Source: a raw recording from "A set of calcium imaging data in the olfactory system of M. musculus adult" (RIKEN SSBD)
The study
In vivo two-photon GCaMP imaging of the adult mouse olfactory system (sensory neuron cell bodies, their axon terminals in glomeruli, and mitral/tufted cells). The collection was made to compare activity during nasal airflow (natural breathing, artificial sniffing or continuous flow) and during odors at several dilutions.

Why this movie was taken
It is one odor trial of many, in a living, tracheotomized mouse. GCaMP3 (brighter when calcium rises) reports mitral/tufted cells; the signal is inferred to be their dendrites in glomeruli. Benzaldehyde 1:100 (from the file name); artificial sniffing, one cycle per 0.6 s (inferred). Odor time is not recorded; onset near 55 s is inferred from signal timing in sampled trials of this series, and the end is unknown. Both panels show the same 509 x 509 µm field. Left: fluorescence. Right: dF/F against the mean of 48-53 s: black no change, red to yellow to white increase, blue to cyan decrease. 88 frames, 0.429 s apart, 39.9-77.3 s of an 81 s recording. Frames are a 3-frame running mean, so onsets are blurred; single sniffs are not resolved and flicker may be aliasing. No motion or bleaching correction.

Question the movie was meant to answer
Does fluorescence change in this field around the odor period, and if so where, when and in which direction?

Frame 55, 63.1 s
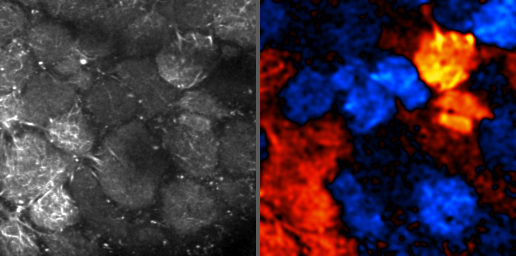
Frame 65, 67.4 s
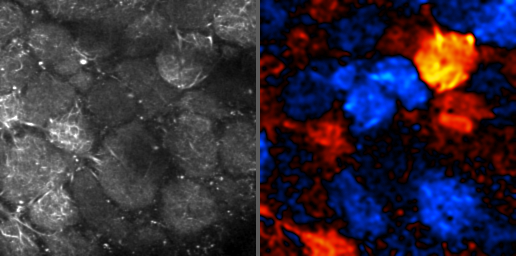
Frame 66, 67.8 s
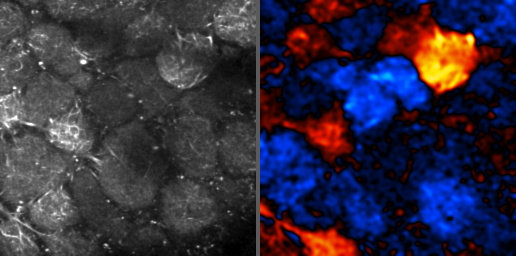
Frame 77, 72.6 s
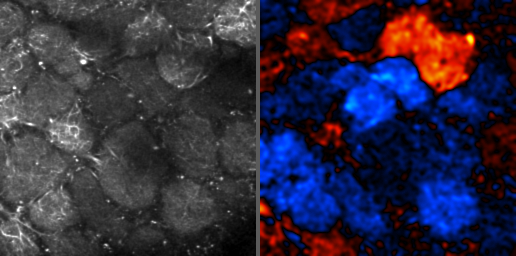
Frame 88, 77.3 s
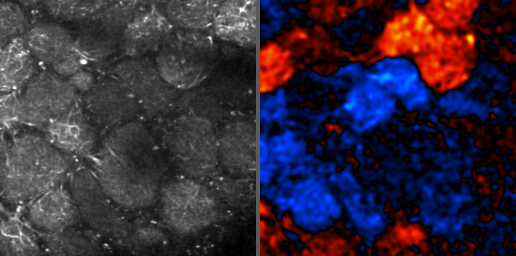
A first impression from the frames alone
Staggered second wave of glomerular activation several seconds after the probable odor offset. Seen: the upper-left neighbour of the upper-right glomerulus is weakly raised at 67.8 s, climbs through about 72 s and holds to the end. The left-edge glomerulus and the one beneath the large central one rise only after about 73 s, although both were strongly excited at onset and had fallen to or toward reference. The top-edge one rises late without an onset response. Each whole tuft takes part and neighbours do not follow, so bleaching or uniform drift cannot explain it. Known: mitral/tufted off responses exist, but usually follow offset quickly. Inference: delays of 1 to 6 s that differ by channel suggest channel-specific clocks, such as recovery from receptor desensitization or depolarization block while residual odor washes out, slow release from inhibition, or concentration tuning to the falling tail. The notes report that the late rises recur in two repeat trials, so they are probably locked to the trial.

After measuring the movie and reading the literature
Smell-processing units light up seconds after odor ends
In one mouse's smell center, six of 21 measured spots, mostly the round units that each serve one type of odor receptor, brightened slowly after the odor response shut off, five of them starting only one to six seconds later, and the same spots did so in all three repeats.

What this cannot show comes first. There are no blank-air trials, stimulus records, dilutions or sensory-terminal recordings, and all three trials come from one field in one animal. Odor-dependence is inferred, and mechanism is untested.

When benzaldehyde reaches this olfactory bulb, some mitral/tufted glomeruli brighten and others dim. The response shuts off with half-change at 67.2-68.2 s. Then 6 of 21 measured regions rise by more than 10 points in 3 of 3 trials. One, the upper-left neighbour of the brightest glomerulus, ramps from offset itself. The other five start 1.2-5.7 s later: left edge, beneath the centre, top edge, a small one, and bottom right. The first and last to start are constant; the order between them varies. Bottom right only returns to rest.

The rises are real. Late-change maps correlate 0.92-0.96 between trials, against about zero for pre-odor maps; shift is at most 0.25 pixel. The four risers named by the first reader end 10-37 pre-odor SD above reference. The three-frame average blurs starts by under half a second and cannot create the stagger. The excerpt ends while most are still rising.

The first reader suggested channel-specific clocks from recovery, inhibition or a falling odor tail. These remain unseparated. A frame-rate alias of the inferred 0.6 s sniff offers a partial test. At rest its phase varies down the frame roughly as a raster scan predicts. Late, it is clear beneath the centre (3/3 trials) and in bottom right, weak at the left edge, seen in one trial in the small one, and absent in the top-edge and upper-left ramps. It is also present late in non-rising regions, so it is no signature of the late wave. It suggests that sniff-coupled drive returns in two of six and that tonic rebound dominates in others. Against a recovery or washout account, only 3 of 7 onset-transient regions re-rise and late maps do not retrace the onset sequence.

OFF activity in mitral/tufted glomeruli is known. PMC13066794 reports persistent OFF ensembles and rebound after suppression; PMC8474650 found 28 of 500 measurements with both on and off responses. What may be left is the repeatable seconds-long stagger, not found in the passages read. Here ON and OFF maps are positively correlated, unlike in PMC13066794. The source paper was not available, and the file name suggests that its Fig. S4 may plot these trials. I class this as a new case of a known kind.

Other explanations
1. Release from lateral/granule/periglomerular inhibition or feedback, no residual odor: about 0.4. For: the upper-left ramp starts at offset; top edge and bottom right had been suppressed. Against: 1-6 s delays after strong responders have collapsed. Proposed for OFF responses in PMC13066794. Not testable here.

2. Recovery from sensory desensitization/block, or tuning to a falling odor tail: about 0.3 together, not separable here. For: 3 onset-transient regions re-rise; sniff alias returns clearly in 2 of 6; top edge and beneath start earlier in each later trial; benzaldehyde was among odors tested where increasing-then-decreasing responses are common (PMC11908152). Against: 4 of 7 onset-transient regions do not re-rise; no reversed onset sequence; trial trend absent in left edge and not steady in bottom right or the small one.

3. Valve or airflow step at offset: fits the immediate 0-1 s increases, not slow rises with different hinges (0.05).

4. Unrecorded second stimulus or residual pulse after about 69 s: different hinges argue against one step, but not excluded (0.06).

5. Trial-time-locked change unrelated to odor: absent at 40-54 s, blanks missing (0.05).

6. Focus, motion, bleaching, bleed-through, display: opposite-signed neighbours and flat nulls (0.02).

Remaining 0.12: mixtures or causes not listed.

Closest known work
PMC13066794 (opened): nearest. Thy1-GCaMP6f mitral/tufted glomeruli, two-photon, awake mice, 5 s odors. Distinct OFF glomeruli, rebound after suppression, activity lasting seconds. Same: glomerular OFF ensembles. Differs: ON and OFF maps anticorrelated there, positively correlated here (0.26-0.78 from 55.4 s on). In the passages read, no start-time stagger between glomeruli. What is left as possibly new: repeatable glomerulus-specific delays of 1-6 s and, in two glomeruli, a returning sniff-frequency component.

PMC8474650 (opened): 28/500 mitral/tufted glomerular measurements with both on and off responses, a few off only; such complex dynamics not seen in the input.

PMC4219419 (opened): mitral cells occasionally show off responses; none detected in external tufted cells.

PMC6397952 (opened): mitral/tufted cells responding to concentration decrements, sniff-to-sniff scale.

PMC11908152 (opened): non-monotonic mitral/tufted glomeruli; no offset analysis in passages read.

PMC8059884 (opened): glutamate input is less sniff-coupled and more adapting at high concentration.

PMC5719977, PMC5951802, PMC3610170 (opened): nothing comparable in passages found; the last warns that sniff bursts in awake mice can mimic offset responses.

Patterson et al. 2013 on odor afterimages: memory and citation only, not found open.

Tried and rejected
- Focus, motion, bleaching, bleed-through: rejected, z only indirectly.
- 3-frame running mean (about 1.3 s): blurs starts by about 0.4 s either way; cannot make delays of 1-6 s or differences between glomeruli. The dF/F panel was not used for traces. Single optical plane: signal from above or below a glomerulus is not excluded. The excerpt stops at 77.3 s, so peaks, durations and any later risers are unknown.
- 'All late rises are delayed': rejected for the upper-left neighbour.
- Fixed full order: rejected; only first and last are constant.
- Reversal of the onset sequence: no support.
- All onset-transient glomeruli return: rejected, 3 of 7.
- Dose depletion over trials: inconsistent, and trial order is inferred.
- Sniff coupling as a common feature of the late wave: rejected. Alias peaks in 2 or more trials also occur in 6 of 15 non-rising regions late, so flicker is not specific to late risers. Phases relative to bottom right repeat across trials within about 20 deg for beneath, left edge and the small one, but after raster correction they do not coincide.

